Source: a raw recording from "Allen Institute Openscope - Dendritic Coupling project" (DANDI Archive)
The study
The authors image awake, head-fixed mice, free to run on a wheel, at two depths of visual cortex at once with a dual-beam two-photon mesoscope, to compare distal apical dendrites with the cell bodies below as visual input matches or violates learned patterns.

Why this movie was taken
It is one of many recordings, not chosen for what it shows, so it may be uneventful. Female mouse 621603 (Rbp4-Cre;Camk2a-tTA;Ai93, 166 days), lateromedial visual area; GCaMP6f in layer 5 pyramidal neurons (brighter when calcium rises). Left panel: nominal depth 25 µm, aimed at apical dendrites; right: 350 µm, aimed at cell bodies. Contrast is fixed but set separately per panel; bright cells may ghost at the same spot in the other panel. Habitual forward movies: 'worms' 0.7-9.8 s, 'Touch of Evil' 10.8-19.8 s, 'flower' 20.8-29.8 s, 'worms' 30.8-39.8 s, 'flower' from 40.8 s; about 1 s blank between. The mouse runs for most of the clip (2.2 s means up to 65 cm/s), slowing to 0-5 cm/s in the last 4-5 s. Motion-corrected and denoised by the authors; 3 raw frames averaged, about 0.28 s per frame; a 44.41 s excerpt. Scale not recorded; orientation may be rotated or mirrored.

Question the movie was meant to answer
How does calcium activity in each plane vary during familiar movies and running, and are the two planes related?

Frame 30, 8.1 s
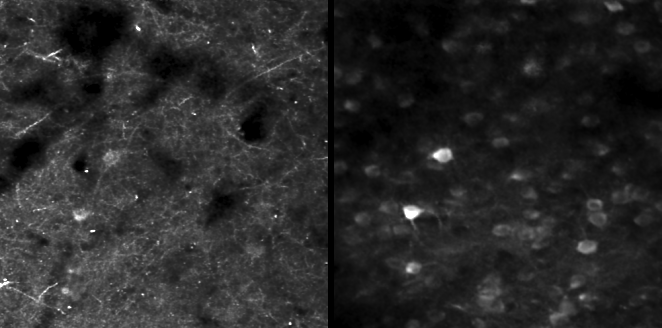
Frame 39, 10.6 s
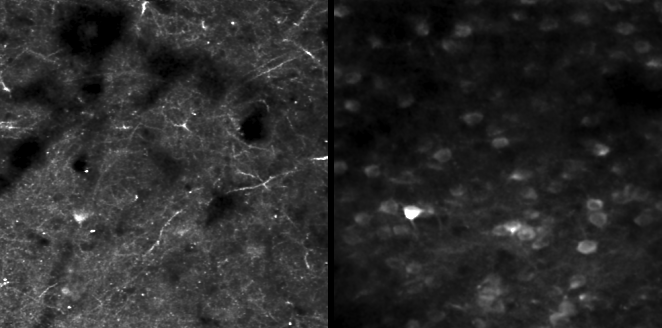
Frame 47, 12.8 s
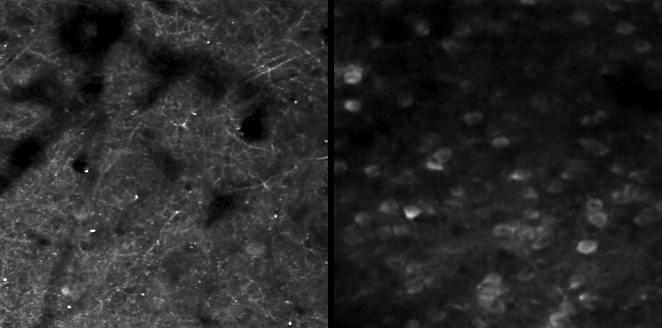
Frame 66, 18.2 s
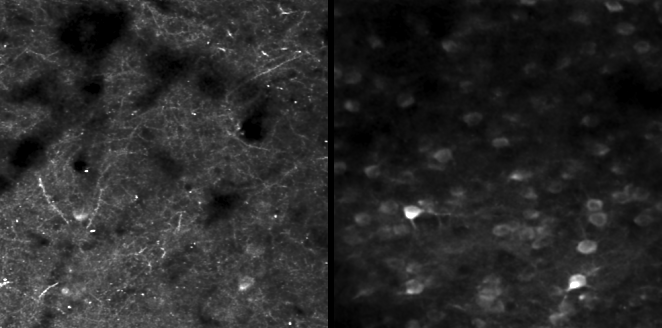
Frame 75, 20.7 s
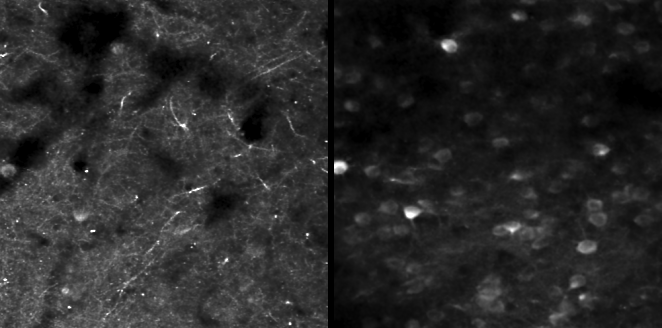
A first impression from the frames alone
One pyramidal cell is active late in every complete movie and quiet in mid-movie, giving an activity cycle of about 10 s. Seen: the cell flares at 8.1, 18.2-18.4, 26.8 and 37.7 s, about 6-7.6 s into each of the four complete movies. It flares again near each movie's end or in the blank (10.3, 19.6, 29.9, 39.9 s). It is near baseline in most mid-movie sheets (5.0-7.5, 15.1-17.6, 23.7-26.0, 34.1-36.0 s). It is also moderately bright at 0.0 s and then dims, as if an earlier cycle were ending. The notes list the flares but not this pattern. The three movies differ in content, so a single image feature is a poor explanation. Inference: the cell could anticipate the learned movie end, or follow an infraslow arousal rhythm of about 0.1 Hz that happens to match the movie period. The 44.1 s flare, about 3.3 s into 'flower' after the mouse slowed, breaks the pattern.

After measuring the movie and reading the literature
One neuron bursts around four movie changeovers
In one 44-second clip, one deep-layer visual neuron of a running mouse went quiet in the middle of each of four complete 9-second films and burst around each film's end, but it broke the pattern in the fifth film and did not repeat it two days later, so chance or a slow rhythm of its own explains it as well as the films do.

The tests that would decide the meaning cannot be run on this clip: many movies, grey screen, altered movie length and pupil. Corrected for choosing the best of 76 locations, the cell's alignment to the movies is not significant (p = 0.09).

The pattern itself is there. One pyramidal-shaped soma in the deep plane bursts around the end of 4 of 4 complete movies and is low at 2-5 s in each. Its bouts cross 1500 units 7.1, 7.4, 5.7 and 6.6 s after movie onset, and 3.1 s into the partial fifth movie, which breaks the pattern. Motion and focus cannot produce it: the surface plane shifts by at most 0.1 px and a steady neighbour varies by 1.2% against 42%. Frame averaging and denoising only smooth the flares. Excerpting is the real hazard, because 44 s contains four cycles. Peaks are clipped, but timing tests that ignore height agree.

The description needs one correction. Large flares follow inside the next movie at 11.7 and 21.5 s, and the third bout trails to 32 s. The activity straddles the changeover, which weakens the idea that the cell anticipates the end.

An unlocked rhythm with the same gaps matches about 30% of the time, random bouts match with p = 0.019 without the fifth bout and 0.14 with it, and the preferred period is broad. Movie content gives no clean account either: 'worms' repeats correlate at 0.43, below two pairs of different movies, and 'flower' repeats disagree over 3.6 s, though the mouse had stopped.

Two days later the same cell is recognisable and shows no cycle in 4 of 4 complete movies, then one transient. That counts against a fixed timer less than it first seems: only 26 of 49 matched cells were clearly active that day, against 49 of 49 before, and 17 lost proportionally more. The mouse was mostly stationary and the movies were reversed.

A corrected screen that retains the target finds no locked all-cycle cell in the 5 other movies. In the main movie it finds a second cell peaking 0.3 s after onset and quiet in mid-movie, which favours an ordinary changeover response and counts against pure chance.

I favour a bursty cell that happened to align (about 60%, inference). The nearest known result is movie-fields, with unstable episode gain, grey-period timing and intrinsic elapsed-time signals close by. What is left as new is one candidate cell active around the ends of three different movies.

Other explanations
1. Movie-content episodes, about 17%. For: 'worms' is quiet at 2-6 s in both showings, with onsets 7.1 and 6.6 s. Against: the two 'worms' showings correlate at 0.43, below 'Touch of Evil'-'worms' 0.74 and 'Touch of Evil'-'flower' 0.62; 'flower' repeats disagree, though the mouse had stopped in the second.
2. Changeover or elapsed-time signal, about 20%, including about 5% for learned anticipation of the end. For: 4 of 4 movies of three contents; the second cell at onset. Against: fifth movie, onset spread of 1.7 s, flares inside the next movie, no cycle two days later (weak, since the whole field was quieter).
3. Running alone: weak. Correlation at most 0.36 at any 2.2-s lag; the cell falls silent at 51-55 cm/s (about 33-35.5 s) and fires at 0-5 cm/s at 44.1 s.
4. Imaging artefact, <3%. Surface-plane shift at most 0.1 px, steady neighbour CV 1.2% against 42%, no identical consecutive frames. Projection is not involved. Averaging 3 raw frames (0.28 s) and denoising smooth the flares but cannot make bouts 8-11 s apart. Excerpting is the real risk: a 44-s clip holds only four cycles and can make a chance run look regular.

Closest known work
Nearest: PMC10619982 (opened in passages). 97% of thalamo-cortical neurons have movie-fields, more than 5 per visual cell, 0.02-20 s long. Same: single visual neurons fire in limited parts of a repeated movie. Differs: one movie, spikes, many repeats. Left as new: only a candidate, one cell active around the ends of three different movies.
PMC8397750 (passages): V1 episodic movie responses, stable in time, unstable in gain across weeks. Same: could explain loss after two days. Differs: V1, identical repeats.
PMC13496207 (passages): elapsed-time and ramping signals in passive mice, argued intrinsic and not predictive. Differs: layer 2/3, intervals 0.5-2.5 s.
PMC10849505 (passages): temporally specific activity in the grey inter-sequence period in V1. Differs: layer 2/3, 1.8-s cycle, gratings.
PMC10860604 (passages): same programme, Gabor violations.
PMC10192216: seen in search only.

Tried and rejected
- Motion, focus and repeated frames as the cause.
- Running drive (at most 0.36) and a field-wide rhythm (correlation with distant cells 0.08).
- The a check screen: it excluded the target, so it is replaced by a check.
- Population locking: 16 of 56 cells have p<0.05 in the main movie and 13 of 54 in rec_15983858, but both repeat movies; 1 of 32 in the Gabor control. Not used for this cell.
- Two days later as a clean negative: weakened by the field-wide fall in activity.
- 157-day match: not trustworthy.
- The failed registration in a check was redone in a check.

